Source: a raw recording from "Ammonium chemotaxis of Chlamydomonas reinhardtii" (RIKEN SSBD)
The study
Live swimming green algae lie in ammonium-free liquid about 2 mm deep (10^6 cells/ml) in nominal 100 mm Petri dishes, under even white light, between two 20 mm agarose blocks. In test dishes one block holds 21 mM NH4Cl, so a gradient develops by diffusion. Wild-type strains, motility, phototaxis and ammonium-transport mutants and AGG1 transgenic lines were compared.

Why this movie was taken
It is one of three listed recordings pairing an eyespot-less mutant with CC-124. Four dishes are seen from above, each with blocks at top and bottom. Inferred from lid handwriting: top row eye3-2 (CC-4316), bottom row CC-124 (agg1-); left column both blocks ammonium-free (control), right column ammonium in the top block. Green is the algae's own pigment and reflects local cell density, through movement or growth; single cells are not resolved. Frames 1, 2, 3, 5 and 9 are photos at 0.0, 2.0, 5.0, 11.0 and 23.8 h after the setup photo; the other frames are black (no photo). Scale about 240 µm/pixel (estimated). Dishes were cropped, rescaled and tiled separately, so small shifts remain; exposure, tint and glare vary.

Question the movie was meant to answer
How does the distribution of cells change over about 24 h with and without an ammonium source, and does it differ between eye3-2 and CC-124?

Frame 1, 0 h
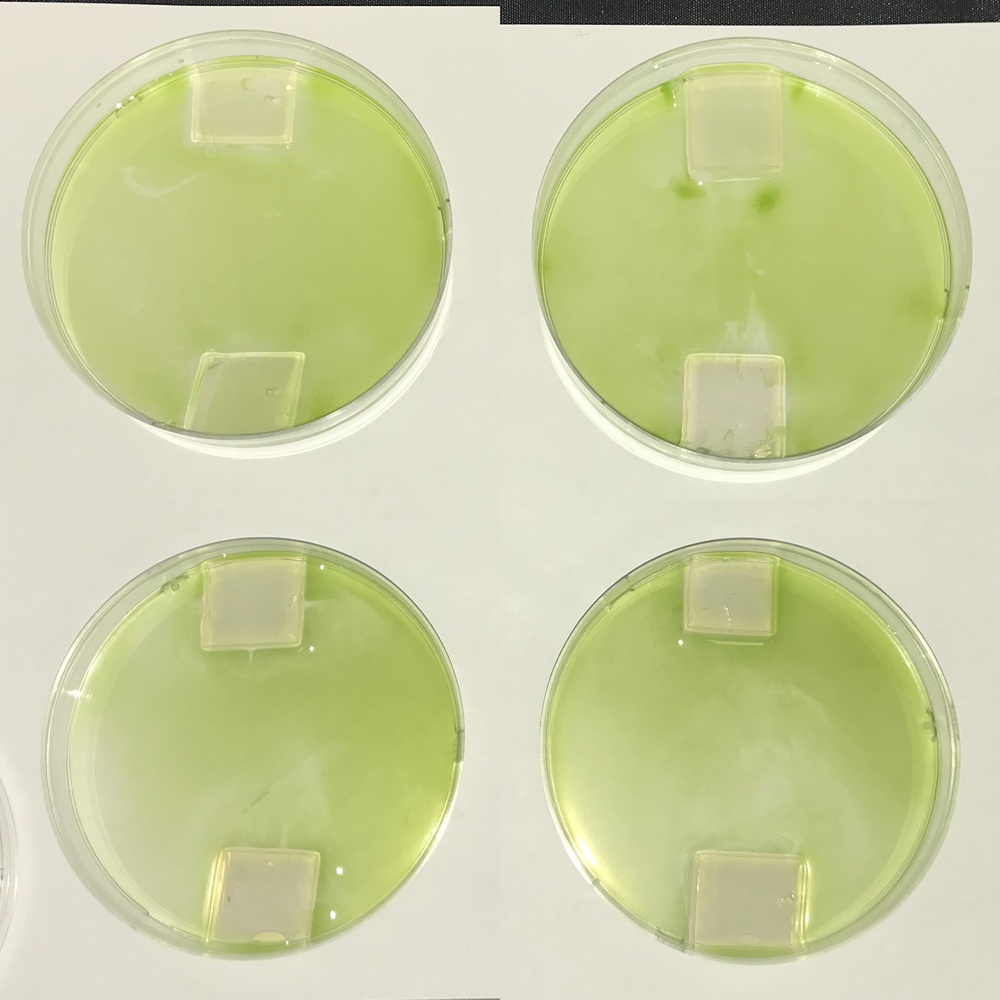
The system is a thin layer of swimming *Chlamydomonas*, in which each cell pulls itself along with two beating flagella. In other work these cells swim at roughly 100 µm/s, so they could cross a dish well within an hour if they held a course. Ammonium is a preferred nitrogen source, taken up through AMT transporters. Diffusing out of a 21 mM block into still liquid, most of it should spread about 1 cm in 2 h and 2-4 cm in a day, with micromolar traces running ahead to about 2 cm by 2 h; stirring would carry it farther. Wild-type cells also steer by light, using a carotenoid eyespot that shades their photoreceptors. eye3-2 lacks the eyespot, so the comparison asks whether cells need it to accumulate at ammonium.

At setup, cells fill the liquid in all four dishes, their chlorophyll showing no broad accumulation at either block. The eye3-2 population is fairly even, but its ammonium dish already has two dense patches just off the source block and smaller ones beside it. These could be a very early response, bioconvective clumping or uneven loading; one photo cannot decide. CC-124 looks denser toward the upper right and paler at the lower left in both dishes, control included, so ammonium is not needed to explain it. Repeat runs show much the same skew at setup, which favours uneven illumination over cell movement. Pale wisps near some blocks are probably glare or mixing streaks.

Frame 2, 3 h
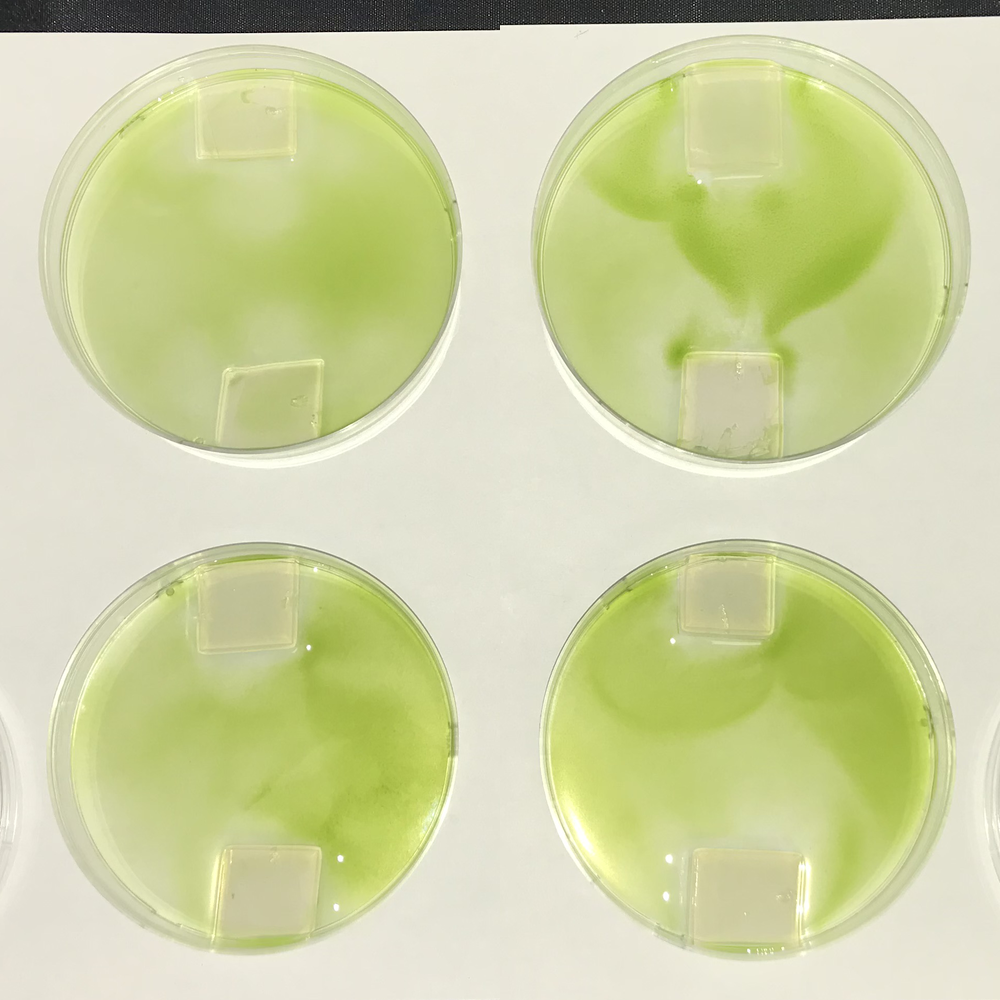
Within the first two hours (photo log), cells in both ammonium dishes have gathered into sharply bounded lobes on the source side, as expected if they accumulate in ammonium-rich liquid. The eye3-2 lobes reach about 35 mm beyond the source block and are densest along their outer edges, while the liquid outside has paled. CC-124 forms fainter arcs nearer its source, about 24 mm out, and its centre and lower half thin out. Paling beside darkening, in so short a time, points to relocation rather than growth.

Diffusion through still liquid could bring micromolar ammonium about 20 mm by now, close to the CC-124 arc but well short of the eye3-2 lobe. Flow, perhaps density-driven or stirred by the swimmers, probably carried ammonium or cells outward there. The controls also turn patchy, with clearings beside their blocks, but lack such crisp fronts, so some clumping needs no ammonium.

eye3-2's early patches by the source are fading into the lobes, and similar small clusters now sit at the ammonium-free block's corners, so patches of this kind need not report ammonium. An eyespot seems unnecessary for the broad accumulation; in other work, cells without both channelrhodopsins still show ammonium chemotaxis (PMC11621555).

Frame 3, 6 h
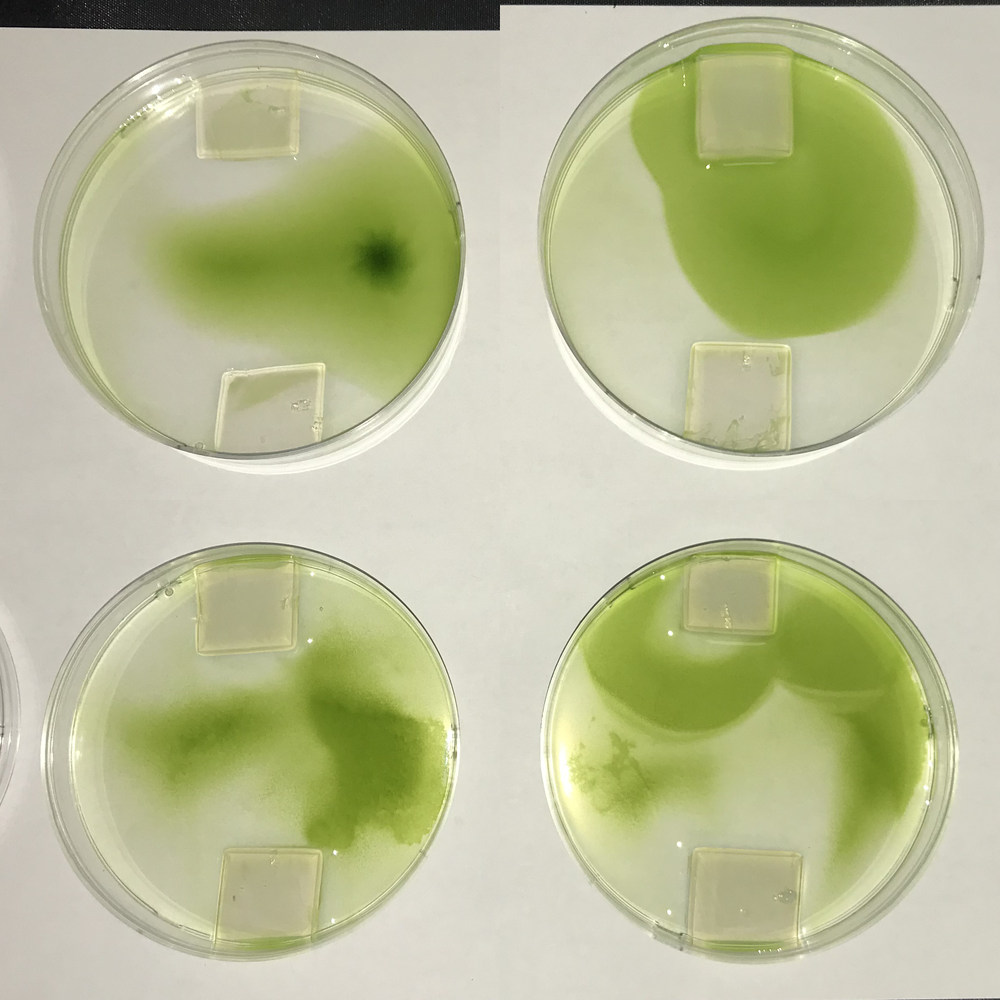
By the third photo (5 h in the log), eye3-2 cells have concentrated into one smooth-edged domain around the ammonium source. The earlier lobes have fused, the pale strip beside the block has filled, and the front has advanced roughly 8 mm while the liquid outside cleared further. The clusters at the ammonium-free block have vanished, so they were transient. Cells probably turn back at an ammonium threshold, which would keep the edge sharp as ammonium spreads.

CC-124 also sharpens into two scalloped lobes, but their front hardly moves, liquid just off the block stays pale, and many cells remain in separate clumps at the sides. Its response looks less complete, with one dish per condition.

The controls now clump strongly too, eye3-2 into a band with a dense star-like focus, CC-124 into two ragged masses, both largely avoiding the blocks. Aggregation itself therefore needs no ammonium; bioconvection or uneven light could drive it. What ammonium appears to add is the position at the source and the crisp boundary.

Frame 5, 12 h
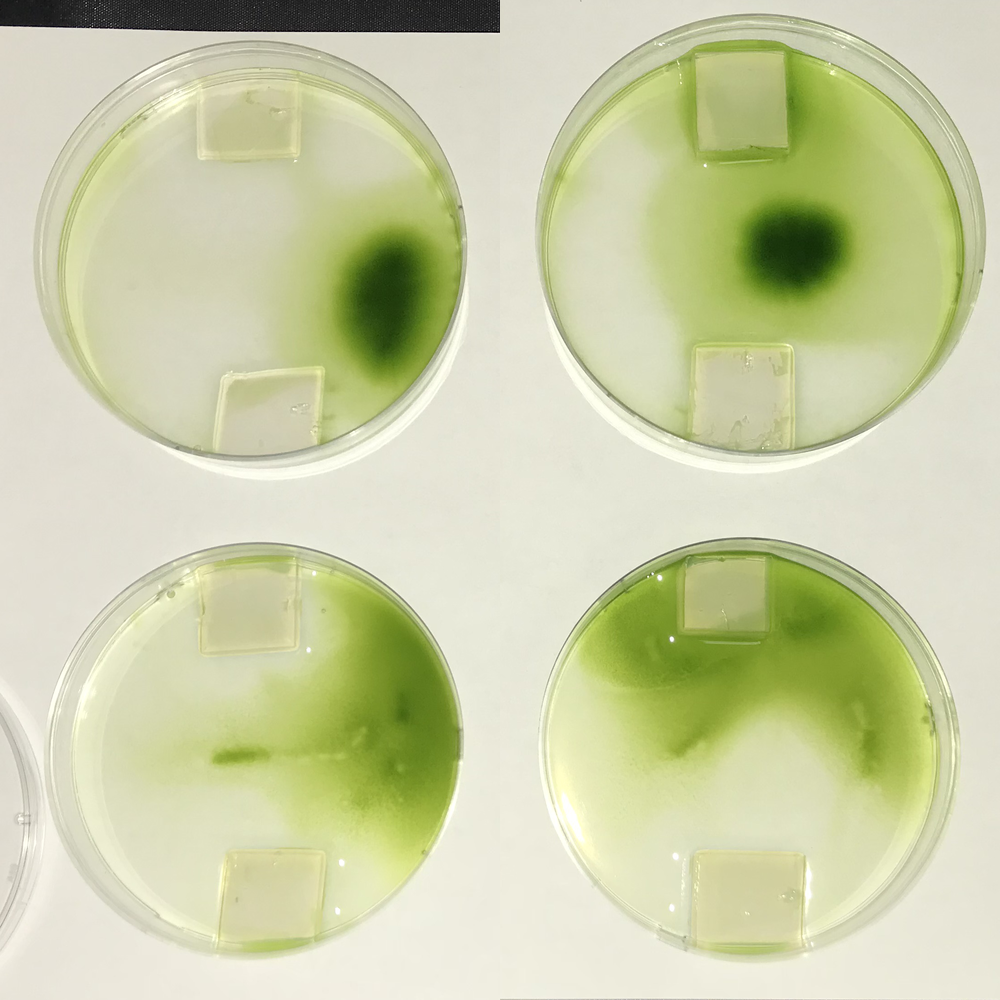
Local self-concentration now dominates in eye3-2. By this photo (11 h in the log), the sharp domain at ammonium has become a soft halo that spreads to the side wall, around a very dense focus about 20 mm across, whose near edge lies about 13 mm off the source. A second, weaker accumulation lines the source block itself, so some cells still hold at ammonium. The control's star-like focus has likewise grown into a dense oval as its band emptied, so ammonium is not needed for the focus. Sinking, cell-laden plumes that draw in neighbours are a plausible cause; settling could add to it. Growth is possible, but thinning around the foci indicates relocation.

CC-124 forms no comparable focus. At ammonium its lobes fuse into a broad arch, the pale liquid off the block fills in and the side clumps shrink, so its response was slower rather than incomplete. Its control gathers against one side, leaving a thin streak.

The crisp boundary was transient in eye3-2, where ammonium may have spread or been consumed, or cells may have left for the focus. One CC-124 lobe still keeps a fairly clear edge close to where it stood, so the gradient has not obviously gone. Source-side bias persists, clearest in CC-124.

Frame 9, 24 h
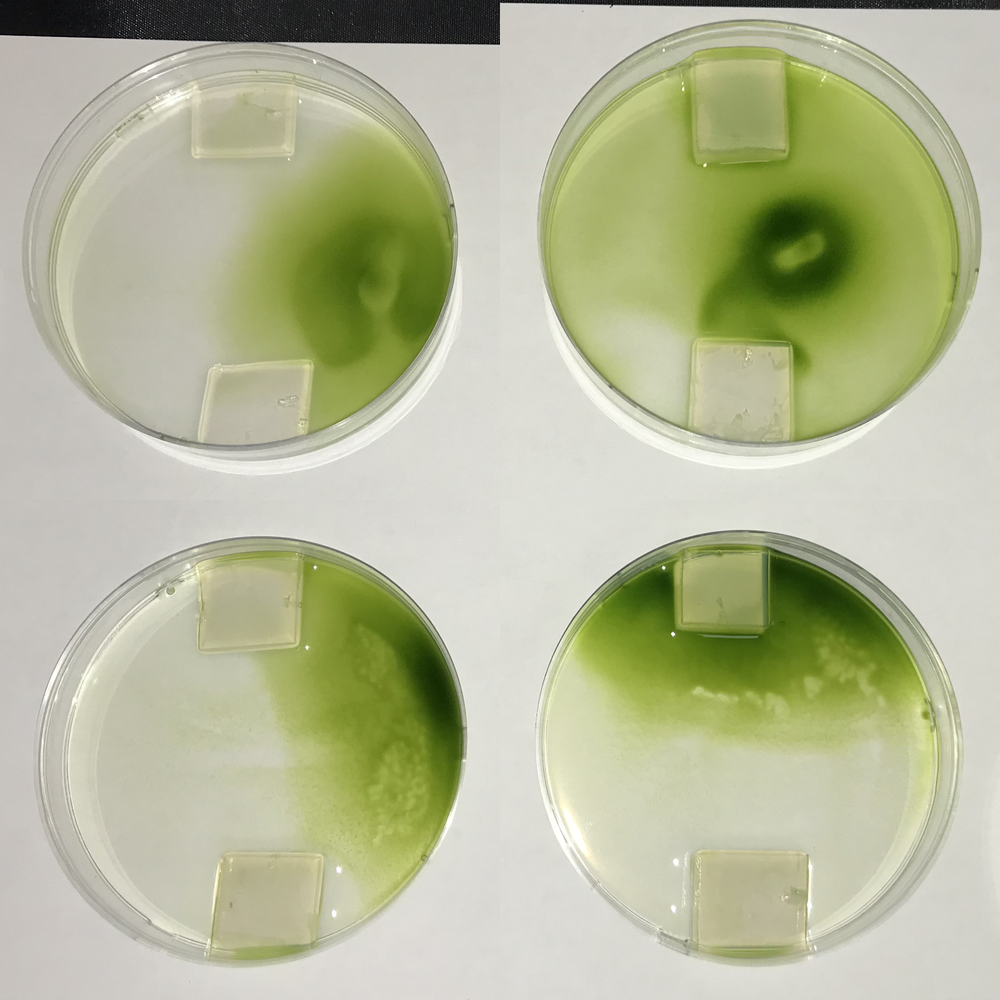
The eye3-2 foci are now breaking up from within. In the control, the dense oval has loosened into a broad cloud over one half of the dish; at ammonium, the focus has become a ring around a paler centre, with a tail reaching the ammonium-free block, while cells fill most of the formerly pale liquid. The centre still holds more pigment than the liquid outside the ring, so it is thinned rather than empty. Crowded cells may be leaving a core short of oxygen, CO2 or light, or settled cells there may have bleached or clumped. Apart from a thin rim at the source block, eye3-2 no longer favours the source side, its two halves now holding about equal pigment.

CC-124 does the opposite, packing closer to the ammonium block and darkest between it and the wall, as its side arms retract. That persistent attraction suggests a usable gradient remains in this dish. Its control masses against one wall and its streak is gone, so gathering continues without ammonium. Pale, mottled patches in both CC-124 dishes could be settled clumps or clearings.

Growth, or more chlorophyll per cell, probably adds to the eye3-2 ammonium dish: it now absorbs roughly 40% more red light than its control in the same photo, against near parity at 5 h. The CC-124 pair shows no clear gain, though tight packing can hide pigment.

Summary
*Chlamydomonas* cells redistribute by swimming, guided by chemical cues, light and, probably, flow they create themselves. At 0 h cells fill all four dishes, though eye3-2 already has dense patches off the ammonium block. By 2 h (second photo) both strains form bounded lobes on the ammonium side while liquid outside pales, which points to relocation more than growth. By 5 h eye3-2 occupies one sharp-edged domain around the source; CC-124 holds two lobes plus side clumps. Both controls aggregate too, without such edges. By 11 h eye3-2 cells pack into a dense focus in both dishes, with a weaker rim at the source block, and CC-124's lobes fuse into an arch at ammonium. By 23.8 h the eye3-2 foci have hollowed or loosened, and cells fill most of the ammonium dish, which absorbs roughly 40% more red light than its control, probably through growth or added chlorophyll. CC-124 packs against the ammonium block while its control masses at one side wall. Ammonium therefore appears to set where cells gather, on top of an aggregation that needs no ammonium. Uptake, cell number and flow were not measured.

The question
The movie answers partly. With ammonium, both strains gather at the source by 2 h and more clearly by 5 h; without it, they clump away from the blocks and end toward one side. An eyespot therefore seems unnecessary for accumulation, in line with normal ammonium chemotaxis in phototaxis mutants (PMC11621555). The strains differ in course: eye3-2 responds strongly and early (2 and 5 h), then forms a focus off the block (11 h) and spreads, losing its source-side bias (23.8 h); CC-124 builds more slowly and is tightest at the source at 23.8 h. The late difference recurs in two repeat runs; eye3-2's early lead does not, since in one repeat CC-124's lobes are at least as clear at 2.9 h. With inferred labels, uneven lighting and sparse photos, the difference cannot be assigned to the eyespot, since strain background or swimming may contribute.

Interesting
1. The eye3-2 front lies about 35 mm beyond the source by 2 h, and at similar distances by 2.6-2.9 h in the repeats, while diffusion from 21 mM should bring 1 mM ammonium about 10 mm and micromolar traces about 20 mm by 2 h. Flow probably carries ammonium or cells. I am fairly sure diffusion alone is too slow unless cells sense less than nanomolar ammonium, but unsure what drives the flow. Dye in the block, ammonium sampling and immotile cells would test it.

2. eye3-2 cells build a dense focus in both dishes by 11 h, and at ammonium it has a paler centre by 23.8 h. Bioconvection could gather cells, then crowding could drive them out or leave settled or bleached cells. Only one of two repeats shows a similar ring, so the hollowing is variable and its cause a guess. Side-view imaging, oxygen sensors and viability stain would help; an eye3-2 line with the gene restored would test the eyespot's role.

3. Both controls end on the same side, even without an eyespot, and the same side recurs in both repeats. A shared light, temperature or tilt bias is therefore likely. Residual light-steering in eye3-2 is possible: other eyeless mutants still steer by light, with the sign reversed (PMC7619489). Rotating dishes and repeating in darkness or under diffuse light would separate these.

